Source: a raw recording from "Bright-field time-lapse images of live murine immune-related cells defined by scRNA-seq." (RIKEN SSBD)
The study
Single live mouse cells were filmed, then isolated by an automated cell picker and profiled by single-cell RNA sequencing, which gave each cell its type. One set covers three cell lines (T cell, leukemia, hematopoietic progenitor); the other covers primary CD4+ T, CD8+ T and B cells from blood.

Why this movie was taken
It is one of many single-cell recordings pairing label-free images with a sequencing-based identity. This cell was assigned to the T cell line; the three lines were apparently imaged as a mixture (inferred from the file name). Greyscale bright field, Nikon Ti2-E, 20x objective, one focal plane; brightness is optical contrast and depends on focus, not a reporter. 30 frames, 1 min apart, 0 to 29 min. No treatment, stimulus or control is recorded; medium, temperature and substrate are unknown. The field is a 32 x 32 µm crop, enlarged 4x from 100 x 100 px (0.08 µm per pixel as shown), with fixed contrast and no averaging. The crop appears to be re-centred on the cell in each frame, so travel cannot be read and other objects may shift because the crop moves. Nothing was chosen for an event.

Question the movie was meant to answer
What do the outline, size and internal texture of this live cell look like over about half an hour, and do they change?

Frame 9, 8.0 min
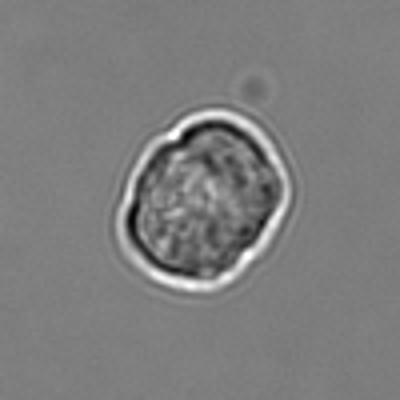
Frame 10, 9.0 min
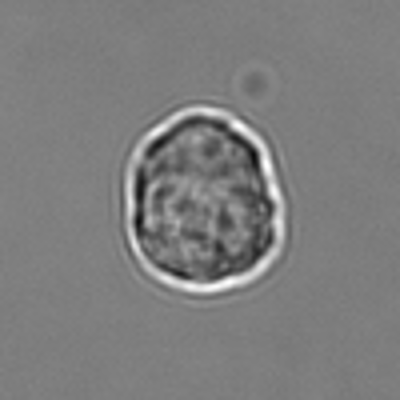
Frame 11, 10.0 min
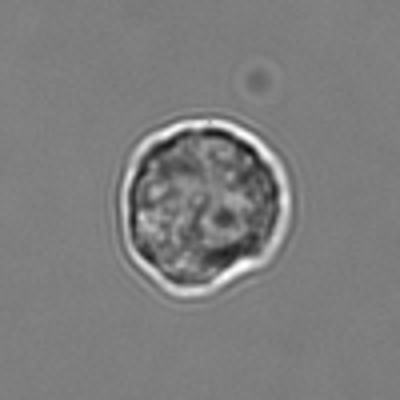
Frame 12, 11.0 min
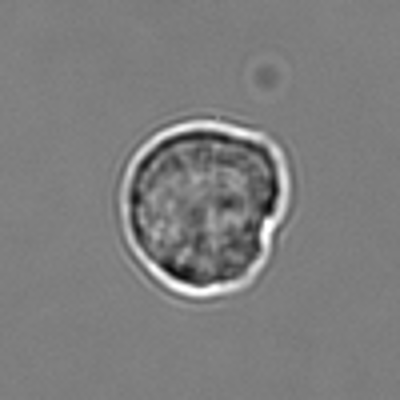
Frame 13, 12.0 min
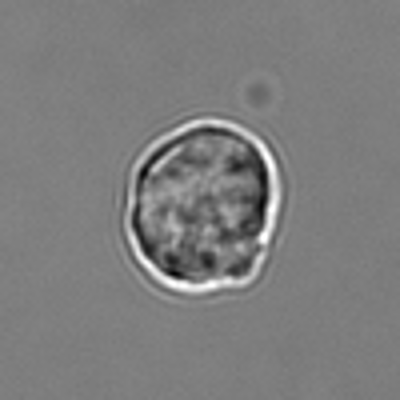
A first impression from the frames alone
The turning seems to keep one handedness through nearly the whole movie. Seen in the frames: the long axis swings about 80° between 7 and 9 min, the dent moves about 40° from 10 to 11 min, the outline moves 35-40° from 12 to 13 min, and the main indentation moves about 120° from 17 to 29 min. All of these bouts go counterclockwise as displayed, and the pauses between them (about 13-16 and 24-27 min) show no clear large return. From 10 min the main dent can be read as one track of very roughly 200°, although its identity is weak at 14-16 min. Inference: random Brownian or convective jostling of a loose cell should reverse sense, whereas several bouts with the same sign suggest a steady torque, either from steady local flow or from the cell itself (a chiral or travelling cortical flow). It is a single cell with a small number of bouts, so chance is not excluded, and a shape wave around a still body could mimic part of it.

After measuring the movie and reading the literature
A T cell's dent circles mostly one way
In one of six cells filmed, a mouse T-line cell, a shallow dent in the outline crept about half a turn counterclockwise over some 13 minutes, but that one-way run could still be chance and the cell's interior was not shown to turn with it.

What is not shown comes first. The idea of a steady torque needs the interior of the cell to turn steadily with its edge, and that test did not come out for it. Inhibitor or dead-cell tests cannot be run on this archive.

What is seen is a round T-line cell whose shallow dents move mostly counterclockwise. Registering each outline against the next gives 16 counterclockwise and 3 clockwise steps, about +330° in all, stable over two outline methods and several settings. A dent goes from 19° at frame 17 to 143° at frame 28 and about 211° at frame 30. The first eight frames have no net sense and frames 15-17 cannot be followed, so the claim shrinks to 'in bouts, from about 7 min'.

This is 1 of 6 cells. An equally clean leukemia cell splits its steps evenly; three others show no one-way run on fewer usable steps, and one is too ragged to test. The run has p=0.011 in this cell alone but 0.075 as the most extreme of six, so chance is not excluded.

Does the body turn, or only the edge? In the leukemia cell the edge shifts by 21-53° in a minute while the interior stays put (correlation 0.49 at zero, 0.20 at the edge's shift), so edges can mislead. In the cell of interest the answer is split. Three early steps have interior and edge agreeing, two do not. At two late steps the interior does not follow the edge, but a still body is no better than a mirror-image turn. In the main bout the score falls midway between a simulated still body and a simulated turning one. The interior pattern fades within two minutes, faster than in the two controls measured, as rolling or stirring would do.

The re-centred crop cannot create rotation, and nothing was averaged. A single focal plane means that rolling could alter the outline.

The most economical reading, by inference, is a deformation travelling round the rim of a loosely held cell, with some true turning mixed in and a sign run that may be luck. The nearest paper opened reports travelling curvature waves on unattached Dictyostelium; circling signalling waves that switch sense are also known. What is left as new is only a slow, mostly one-way example in one T-line cell. The record says nothing of it, and no source paper was found. Faster filming of many cells with a nuclear marker would decide.

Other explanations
1) Passive turning or rolling of a loose cell by irregular jostling, sign run partly chance and selection: about 35%. For: 1 of 6 cells, p=0.075 family-wise; no net turn in frames 1-8; interior memory is lost faster than in the two controls measured (0.08 above background at 2 min vs 0.20 and 0.16), as out-of-plane tumbling would do; per-step texture shifts have both signs. Against: nothing strong; the run of 16:3 is unusual for independent steps.
2) Steady external flow: about 5%. Against: plate14_90 on the same plate has no one-way outline drift and its interior bright spot lies at 34-130° in 26 of 30 frames; the out-of-focus dot beside this cell keeps a bearing of 61-76° and the cell stays within 2.4 µm of its start relative to it, though the dot may be stuck to dish or optics.
3) Cell-intrinsic chiral torque: about 8%. No sign bias in the other T-line cells (two weakly testable); no perturbation; mean texture asymmetry in this cell not significant at any lag (best p=0.054 at 2 min of four lags), and the controls give values as extreme (p=0.046 clockwise, p=0.023 counterclockwise).
4) Segmentation, focus or crop artefact: about 2%. Two outline methods agree and give balanced signs in plate13_5.

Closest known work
Nearest, PMC3305346 (Driscoll et al. 2012; opened at passages): unattached Dictyostelium cells carry travelling curvature waves along the boundary at about 35 µm/min, absent in non-adherent myosin II nulls. Same: a shape feature travels round a loosely held cell. Different: amoeba, front to back on alternating sides, far faster (here about 10-25° per min at 6.2 µm radius, roughly 1-3 µm/min). What is left as new: only that one T-line cell did this slowly and mostly one way.
PMC12148041 (opened at passages): actomyosin waves deform swimming Drosophila fat body cells; it cites T lymphocytes swimming by rearward cortical flow with a minor role for deformation. No circling.
PMC8479871 (opened at passages): PIP3 waves in nearly spherical, actin-inhibited Dictyostelium circle and switch between clockwise and anticlockwise. Same: temporary handedness on a round cell. Different: signalling wave.
PMC10942803 (not opened, abstract): intrinsic handedness of mouse myoblasts on patterns; population bias, adherent cells.
PMC9337749 (opened, no match for circus, rotation or travel); PMC7028084 (opened, nothing on circling in the passages searched); PMC7499394 (T cell swimming) not available.

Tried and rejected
First dot tracking locked on to the cell edge, replaced by a search outside the outline. Two runs failed (a check error, a check no output) and were redone. Texture registration recovers a synthetic 30° turn half mixed with unrelated texture (29-32° in this cell), and in simulation separates still from co-turning over f20-25, yet real texture here fades within about 2 min, and lags of 3-5 min were uninformative. Outline-aligned texture beat its mirror in 11-13 of 18 steps in this cell but also in 11-12 of 17 in plate13_5, so that test shows nothing. Projection or averaging: single focal plane, no averaging. The crop is re-centred, which removes translation but does not rotate the image, and angles were taken about the measured centroid. The single plane does matter: rolling out of plane, or a change in which section is in focus, could mimic part of the outline change. At 1-min sampling, large turns between frames could be aliased.

